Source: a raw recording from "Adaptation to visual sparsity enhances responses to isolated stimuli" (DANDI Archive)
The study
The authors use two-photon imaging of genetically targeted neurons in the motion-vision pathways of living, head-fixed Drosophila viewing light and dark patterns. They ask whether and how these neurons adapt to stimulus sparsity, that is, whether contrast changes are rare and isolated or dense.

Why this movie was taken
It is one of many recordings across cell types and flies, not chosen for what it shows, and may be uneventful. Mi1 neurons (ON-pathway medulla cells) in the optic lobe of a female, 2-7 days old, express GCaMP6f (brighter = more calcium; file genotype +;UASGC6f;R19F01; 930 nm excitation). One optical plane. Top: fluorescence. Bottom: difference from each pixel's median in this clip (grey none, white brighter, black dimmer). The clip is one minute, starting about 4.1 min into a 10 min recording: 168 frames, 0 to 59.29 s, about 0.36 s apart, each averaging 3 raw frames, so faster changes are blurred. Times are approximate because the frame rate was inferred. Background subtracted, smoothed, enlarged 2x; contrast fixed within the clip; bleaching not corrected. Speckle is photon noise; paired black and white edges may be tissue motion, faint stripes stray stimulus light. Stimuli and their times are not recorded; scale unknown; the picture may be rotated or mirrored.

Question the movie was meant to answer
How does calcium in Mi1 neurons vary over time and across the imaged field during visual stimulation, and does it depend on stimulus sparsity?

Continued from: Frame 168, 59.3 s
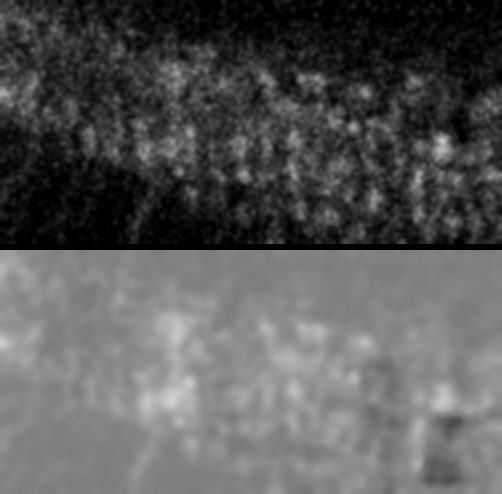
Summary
Mi1 cells tile the medulla column by column. From other work, light reduces L1 glutamate release, relieving Mi1 of inhibition, with GABA also contributing (PMC6845231); calcium then enters its arbors, which GCaMP6f reports. At 0 s calcium was raised across much of the band, then fell unevenly and rose again to about 5 s. From about 1 to 22 s an active group stayed mostly high while neighbouring strips rose and fell separately. The ring-like arbor was high to 11 s, and a block of columns rose at 22.0 s. One narrow strip flared at 23.1 s and cleared by 25.2 s. The long-active pair peaked at 30.5 s and was low by 35.1 s. After a quiet period near 40 s, strips in the far half and middle rose at 46.9 s, followed by shared pulses every 1 to 2 s from 48.6 to 59.3 s.

One revision: the tissue probably moved between focal depths. The pair's brightness, unlike that of most other sites, follows small slides of the whole neuropil, and the fine pattern of arbors changes across the band from 6 to 8 s and again from 45 to 48 s. The steady level of the pair, ring and strips is therefore uncertain. The late pulses are not: arbors keep their pattern and brighten roughly in proportion, as a shared calcium rise should.

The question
Partly. The movie shows that Mi1 calcium varies over time and across the map. Activity is concentrated in one group at 6.0 s, raised at the far end while that group is low at 25.2 s, in strips crossing the band at 46.9 s, and in many columns at 59.3 s. Staggered local rises and falls argue against bleaching or one shared drive as the main cause, although focus shifts distort the amounts.

It does not answer whether calcium depends on sparsity. Stimulus times and types are unknown, so isolated activity cannot be equated with sparse stimulation, or declining responses with adaptation. Repeated pulses show only that the cells remained responsive.

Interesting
1. Paired arbors near opposite margins rise together (23.1, 46.9 s). They could be one Mi1 cell's terminals in two layers, sharing a depolarization. Moderately sure at 23.1 s, less at 46.9 s, when the plane was changing; only faint bridging processes were seen. Sparse single-cell labelling with multi-plane imaging would test this and show whether the layers differ in calcium clearance.

2. One narrow strip flares almost alone at 23.1 s. It could reflect a small local light step or spontaneous activity. The calcium rise is fairly secure, its origin unknown. Repeating the recording in darkness, mapping the receptive field and silencing L1 would separate these.

3. The long-active pair holds its signal for many seconds, then stays low from 35.1 s to the end. Repeated drive, a sustained Mi1 component, lasting inhibition or changing focus could explain this. Low confidence in a neural switch, because its level follows tissue displacement, although its recovery at 26 to 28 s came without any. A calcium-independent red marker and volumetric imaging, with logged stimuli, would separate depth from calcium.

